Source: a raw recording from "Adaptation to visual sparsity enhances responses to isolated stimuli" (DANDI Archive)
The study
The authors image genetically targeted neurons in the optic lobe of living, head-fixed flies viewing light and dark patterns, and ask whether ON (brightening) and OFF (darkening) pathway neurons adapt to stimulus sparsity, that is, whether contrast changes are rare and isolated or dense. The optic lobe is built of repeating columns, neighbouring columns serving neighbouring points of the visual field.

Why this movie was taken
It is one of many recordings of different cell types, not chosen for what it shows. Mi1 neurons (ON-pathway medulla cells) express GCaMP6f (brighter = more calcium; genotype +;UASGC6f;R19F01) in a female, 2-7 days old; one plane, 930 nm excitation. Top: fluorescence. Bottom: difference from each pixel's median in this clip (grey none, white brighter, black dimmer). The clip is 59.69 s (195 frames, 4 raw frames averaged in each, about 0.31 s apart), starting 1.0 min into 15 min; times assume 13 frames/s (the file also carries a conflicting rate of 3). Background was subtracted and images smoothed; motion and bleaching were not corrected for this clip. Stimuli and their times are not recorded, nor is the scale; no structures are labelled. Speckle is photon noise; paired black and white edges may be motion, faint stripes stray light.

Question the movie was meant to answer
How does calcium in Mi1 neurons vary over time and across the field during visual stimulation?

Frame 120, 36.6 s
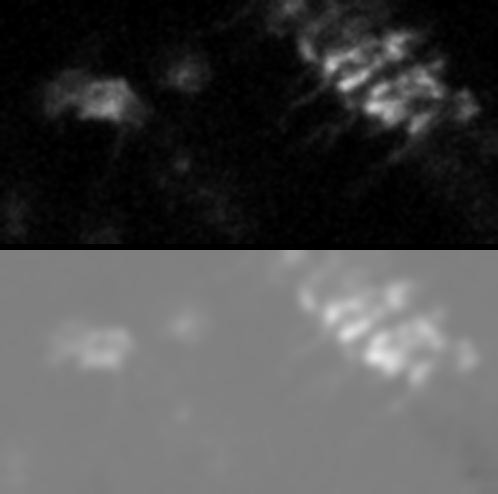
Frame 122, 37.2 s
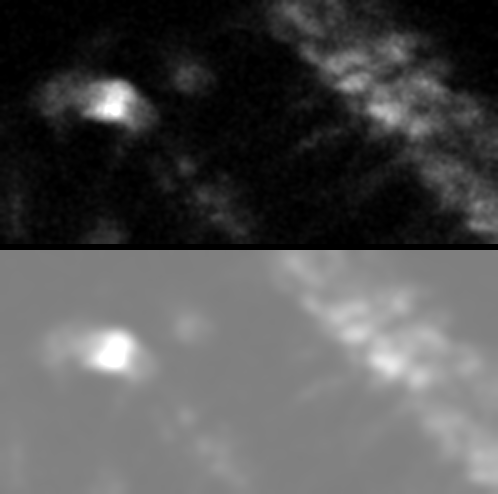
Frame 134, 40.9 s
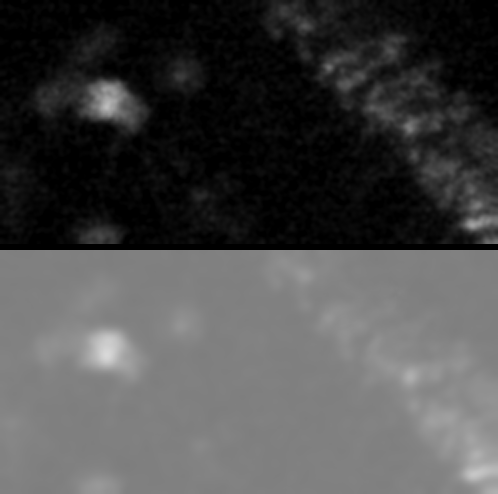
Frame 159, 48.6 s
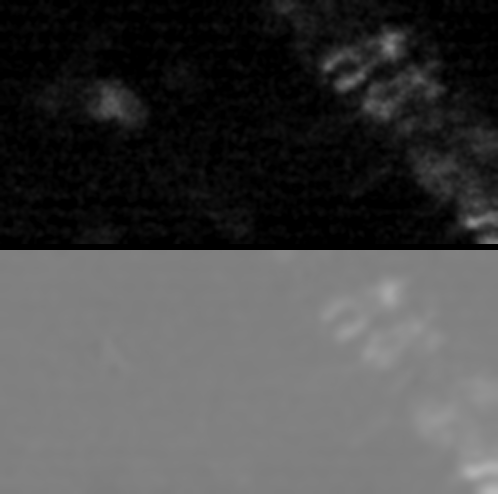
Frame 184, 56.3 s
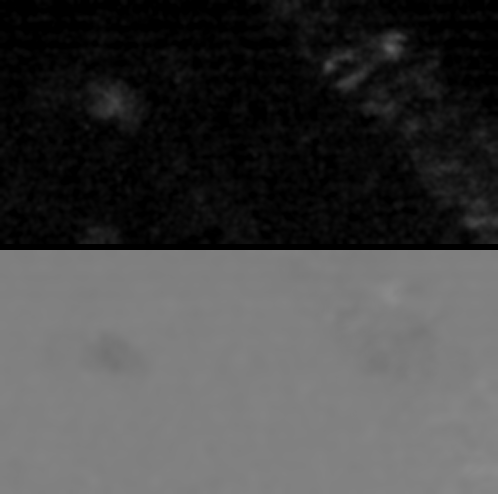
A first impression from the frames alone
Large isolated episodes give way to small, frequent, patchy activity when stray light appears. Seen: before 39.7 s the row alternates between large responses and seconds of quiet. Stripes appear at 39.7 s and persist, and the lower tufts jump one frame later. After about 42 s peaks are smaller, the floor is raised and events are more frequent. Inference: this looks like a change from rare to dense input, the variable the study concerns, so the smaller peaks could reflect adaptation, lower local contrast, or calcium that never clears between events. Display content and adaptation are confounded here. The upper tufts' repeated similar peaks from 49.8 to 54.8 s argue against simple bleaching.

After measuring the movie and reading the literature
Fly neurons change rhythm when display lights up
In one recording, large separate bursts across a row of fly visual neurons gave way to smaller, steadier activity when stray light from the display appeared, but whether brightness, the pattern shown or adaptation caused this cannot be told without the stimulus record.

What cannot be tested comes first. There is no stimulus log, no identical probe before and after, and one switch in one movie. The cause of the change is therefore open, and three other Mi1 movies do not all fit a simple account.

The switch itself is real. Display stripes appear abruptly at frame 130, 39.69 s, and persist in 6 of 6 later blocks. Before that, even in the large episodes, stripe signal is within its null, where 5% of the later level would have been seen. So the display went from dark or nearly dark to lit. Lower tufts jump one frame later, but upper tufts had begun two frames earlier. Afterwards the 95th percentile of calcium is 28-54% of before and the floor rises, both in 12 of 12 bins, and near silence falls from 58% to 7% of the time. Against circular shifts the peak fall gives p = 0.026, the floor rise only 0.16. More frequent events holds, with a size that depends on threshold; patchiness does not hold.

Could processing have made this? Averaging four frames hides fast events and aliases the stripe rhythm, the same throughout. Background subtraction shifts levels by about 10 units, too little. Clipping of dim pixels could lower faint stripes; my injection was added after decoding and does not test that. The excerpt starts one minute in, so earlier history is missing.

The ordinary reading is that Mi1, an ON cell, shows a transient then a plateau when light comes on, as PMC13211874, the nearest paper opened, reports. My checks weaken it as the main cause. In 834 Mi1 rises in 6 of 6 stripe-weak spells, in 823 the floor falls after stripe onset, and in 753 a similar change from large slow to small quick events occurs with stripes on both sides. A change of pattern may be enough, so the first reader's rare-to-dense idea stays possible, though mean light differs about 30-fold here and confounds it.

What is left as new is narrow: 4 of 4 complete early episodes begin without detectable display light. A small or dim moving object on black is my preferred account, since L3 915 shows a regular 2 s cycle in a nearly stripe-free spell. The source abstract treats sparsity and allows ON-cell responses to dark, but the paper could not be read. The result is a confirmed display switch with an unresolved cause.

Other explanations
1. Rare to dense pattern, with sparsity adaptation (first reader): about 0.2, raised after the checks. For: 753 changes from slow large to quick small events while lit on both sides; the dataset studies sparsity. Against: stray light here differs about 30-fold, so mean light is confounded; no common probe.
2. Luminance gain control or lower local contrast: about 0.25, overlaps with the best explanation. PMC11450186 shows this in Tm cells, not Mi1. Untested here.
3. Calcium that never clears: about 0.05 alone. Against: tuft decay in 2 of 2 episodes fitted is 0.5-0.8 s after a fixed 60-unit baseline, while later peaks are about 4 s apart at prominence 150. Continued drive would be needed.
4. Bleaching, drift or processing: about 0.05. Against: change within seconds, repeated peaks, shifts about 1 px, off-tissue change 2 to 11 units. For 823, bleaching is not excluded.
5. Early episodes are spontaneous or dark-driven: about 0.15. For: no detectable light, and 834. Against: L3 915 shows a regular 2 s cycle (6 peaks, 5.54-15.69 s) in a nearly stripe-free spell, with at most a borderline stripe signal in its dips (0.73, null 95% 0.67), so a small or dim stimulus can escape this measure.
Figures overlap and do not sum to one.

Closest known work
Nearest opened: PMC13211874 (passages). Same: Mi1, GCaMP6f, transient then plateau in full-field light, baseline at light-off. Different: controlled flashes, no large episodes before light. Left over after it: large episodes without detectable light, and Mi1 rising when stray light weakens in 834.
PMC11450186 (passages opened): luminance gain control by pooled normalisation. Same: responses scaled by background light. Different: Tm cells, known stimuli.
PMC8371135 (passages opened): bars on dark or bright background; a dark background raises baseline calcium of OFF Tm cells. Different: OFF pathway.
PMC7485980 (passages opened): L2 flash responses and serotonin; not a match.
PMC10752861 (opening only): normalisation model, not Mi1 data.
PMC7003801 (temporal contrast adaptation): could not be opened, so untested.

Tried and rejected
- Raised floor as background subtraction: rejected, off-tissue change 2 to 11 units.
- Bleaching and drift in this movie: rejected.
- Late small peaks as photon noise: largely rejected; noise-only count 0.59 against 4.19 (prominence 80), 0.00 against 2.47 (150).
- Stripes masked by bright tissue: rejected; strong at frames 131-132 with bright tissue, and in 834 an injected 2.13 reads 2.15 in bright frames.
- First demodulation control leaked at onset; replaced by frequency surrogates.
- My earlier statement that 753 stripes weaken near 34 s: withdrawn; only coherence falls, per-frame amplitude stays.
- 834 stripe loss as phase jitter only: not the whole story; per-frame amplitude falls from 3.69 (neighbour 1.22) to 2.11 (neighbour 1.59), leaving a small excess.
- Greater patchiness: not supported.
- Shared schedule with L3 915 (both 11994 frames): suggestive only.
- 15 min raw-file test: impossible with the clip.

